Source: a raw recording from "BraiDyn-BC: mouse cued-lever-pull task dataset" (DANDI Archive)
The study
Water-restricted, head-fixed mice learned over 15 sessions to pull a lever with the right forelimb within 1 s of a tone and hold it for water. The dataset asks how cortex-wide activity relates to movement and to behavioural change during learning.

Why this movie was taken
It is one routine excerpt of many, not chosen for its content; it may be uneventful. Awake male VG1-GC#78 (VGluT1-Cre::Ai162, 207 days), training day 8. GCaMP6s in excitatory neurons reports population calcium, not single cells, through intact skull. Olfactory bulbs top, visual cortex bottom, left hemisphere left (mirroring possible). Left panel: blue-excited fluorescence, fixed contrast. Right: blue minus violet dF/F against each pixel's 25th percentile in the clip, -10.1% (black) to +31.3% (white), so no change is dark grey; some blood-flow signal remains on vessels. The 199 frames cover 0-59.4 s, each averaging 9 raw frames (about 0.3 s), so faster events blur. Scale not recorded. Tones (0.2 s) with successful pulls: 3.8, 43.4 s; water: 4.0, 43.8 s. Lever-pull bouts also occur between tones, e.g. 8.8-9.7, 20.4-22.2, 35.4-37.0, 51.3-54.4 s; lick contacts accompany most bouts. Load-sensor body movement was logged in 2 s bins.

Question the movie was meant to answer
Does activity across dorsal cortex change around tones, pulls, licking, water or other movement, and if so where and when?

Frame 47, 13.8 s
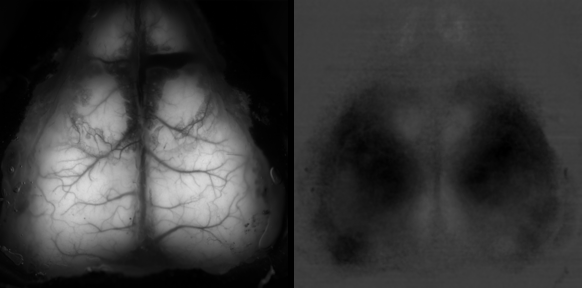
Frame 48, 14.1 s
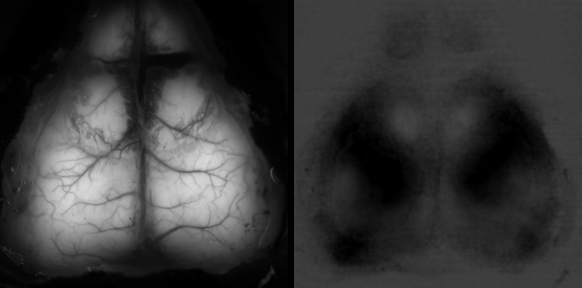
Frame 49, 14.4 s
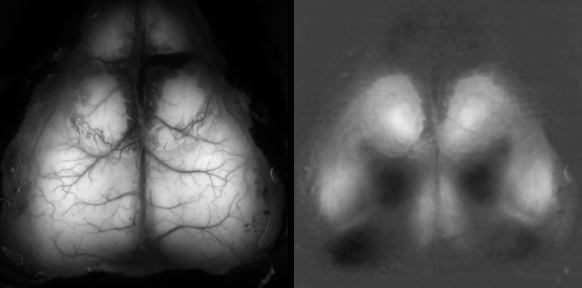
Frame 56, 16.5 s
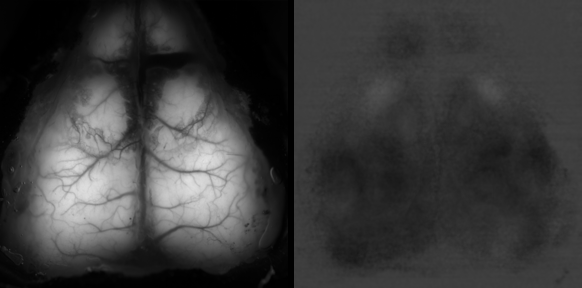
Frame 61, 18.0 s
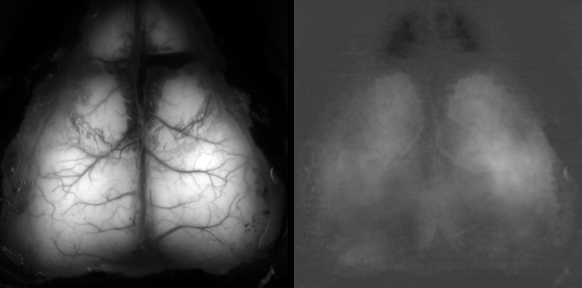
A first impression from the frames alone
Paired anterolateral frontal patches hand over to medial frontal and retrosplenial cortex within one frame as somatosensory cortex sinks. Seen: at 13.5 s faint paired anterolateral frontal patches stand out; by 13.8 s they are gone, medial frontal and retrosplenial tissue stands out instead, and somatosensory cortex is much darker. The same switch occurs from 16.5 to 16.8 s. Pulls follow at 14.4 and 17.7 s, so both switches come 0.6-0.9 s before recorded pulling. Inference: this could be an ordered premotor sequence inside the apparent quiet period, for example from an anterolateral licking or preparatory area to medial motor and retrosplenial networks. The notes list the patches and the medial rise separately but not this repeated order. Two clear repeats only.

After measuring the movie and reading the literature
A frontal-to-midline switch, absent before most pulls
In two dips of brain activity, patches at the outer front of a mouse's cortex faded just before midline areas stood out, but this quick switch came before only 2 of 47 uncued lever pulls in six movies, the same two that were first noticed, so these clips do not show that it prepares movement.

This mouse pulls a lever and licks every 3-4 s, mostly uncued, and its dorsal cortex rises and falls with each bout. The reader saw paired anterolateral frontal patches give way to midline cortex in one 0.3 s frame, twice, and suggested an ordered premotor sequence.

The decisive tests at raw frame rate, over whole sessions and with face video could not be run here. Those that could came out against the idea. A strict one-frame switch precedes 2 of 13 uncued pulls in this movie, 0 of 12 on two other days of the same mouse, and 0 of 22 in three other animals. The two are those that prompted the claim. Of ten detected switch frames, only these two had an uncued pull 0.3-1.5 s later.

The images themselves are real. At 13.5-13.8 s the patches fall from +2% to -4% while the midline gains 1-1.6%, so it mainly stands out through sparing while somatosensory cortex sinks. At 16.5-16.8 s the patches fade from 2% to near zero and retrosplenial cortex rises from about -3% to +8%, a true transient. Both appear in raw blue fluorescence without image shift. Frame averaging and the per-pixel baseline did not create these patterns, but do limit 'within one frame' and exaggerate 'stands out'.

Frame-by-frame maps show the patches as remnants of lateral frontal activity after the previous bout. From 0.9 to 0.3 s before uncued pulls, anterolateral signal falls in 12 of 13 cases, but retrosplenial signal falls too in 11. Elsewhere the patches end without a retrosplenial rise (29.7 s), or it comes at pull onset (8.7, 11.4 s).

Some measurements go the other way. Frontal cortex rises before pulls on day 6 (medial frontal in 4 of 4), showing general frontal pre-pull activity. Retrosplenial change lags frontal change by about a frame in all three movies of this mouse, but equally for all frontal regions and not significantly in other animals. A two-frame criterion raises the count to 4 of 47. A main-movie shift test gave p=0.02 with thresholds drawn from the same frames. The post-bout timing of patches is not tighter on day 7.

The nearest opened study, Mitelut et al. (PMC9671502), already reports negative pre-pull phases and oscillations imposed by repeated pulling; lateral-to-medial and retrosplenial motifs are also published. The source paper maps pull-aligned activity in 333 ms bins (Fig. 7c caption) without describing this order.

I conclude that two real pattern changes were seen. Their link to movement preparation is not supported in these six one-minute clips; their cause and anatomical identity remain untested.

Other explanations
(a) Occasional real premotor sequence in this mouse: about 5%. For: 2 of 13 onsets, bilateral; RS change lags AL change by about one frame in 3 of 3 movies of this mouse (asymmetry +0.24 to +0.26, p 0.01-0.02). Against: the lag is the same from FR and MF, so not specific to the patches; p 0.06-0.26 for AL-RS in the 3 other animals; AL does not lead MF (p 0.09-0.90 in 6 movies); 0 of 12 onsets on this mouse's other days.
(b) Unlogged small movements (whisking, tongue, posture) drive the patches or the RS transient: about 13%. For: the paper says forepaws and nose start before lever onset and RSPagl follows pupil dilation. Untested: no video or pupil trace here; body-movement bins are 2 s. Can coexist with the best explanation.
(c) Blood flow, motion or display: about 2%. Against: present in raw blue, areal and bilateral, no shift. No separate violet channel was available, so blood flow is not excluded outright; an 11-12% change in 0.3 s makes it unlikely (inference).
Could processing have made it? The patterns, no. The 'within one frame' label, partly: each frame averages 0.3 s, so true order and speed below that are unknown. 'Stands out', partly: zero is each pixel's 25th percentile in this clip, which makes spared midline look active in event 1. The pull association could come from a one-minute excerpt in which a pull comes every 3-4 s.

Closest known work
PMC9671502 (opened by passages; Mitelut et al. 2022), the nearest: wide-field calcium before self-initiated lever pulls in mice. Same: a negative phase precedes pulls, recent repeated pulls impose oscillations, limb somatosensory then motor cortex is most informative. Differs: time scale of seconds; no anterolateral-to-midline switch in the passages read.
PMC12871110 (opened by passages): recurring motifs in resting recordings, including a lateral-to-medial somatosensory-motor wave (motif 3), parietal/retrosplenial and retrosplenial transients (motifs 10, 1), and cortex-behaviour coupling in the second before movement. Differs: no task; not this two-step order.
PMC10120783 (opened by passages): marginal decreases across cortex before spontaneous locomotion; no such switch in the passages read.
PMC8285666 (not opened, abstract): orofacial suppression in cued licking. PMC10255067 (not opened, abstract): anterolateral motor cortex in spontaneous licking and forelimb movement.
Left as new: only the particular two-frame pairing in two troughs, with no demonstrated link to pulling.

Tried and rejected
First registration gave no output; a faster one worked (correlation 0.974-0.985), but other animals were fitted by brain outline, so small patches there are approximate and their absence is weaker evidence. Hand-over criteria were set after seeing the events; varying AL threshold (1-2%), ROI radius (5-10 px) and lag (1-2 frames) gave 1-2 of 13 main-movie onsets. Allowing two frames at 7 px and 1.5%: 4 of 47 onsets in all, 22 detected frames of which 5 were followed by an uncued pull, with day 7 at 2/3 against a base of 0.33. Including cued pulls, one day-8 other-mouse switch (44.7 s) is followed by a pull, just after a tone. Whole-template correlation was dropped (templates share the trough, r=0.49), and lag of contrast maxima was scattered from -6 to +6 frames. The circular-shift p=0.02 is not used as support.

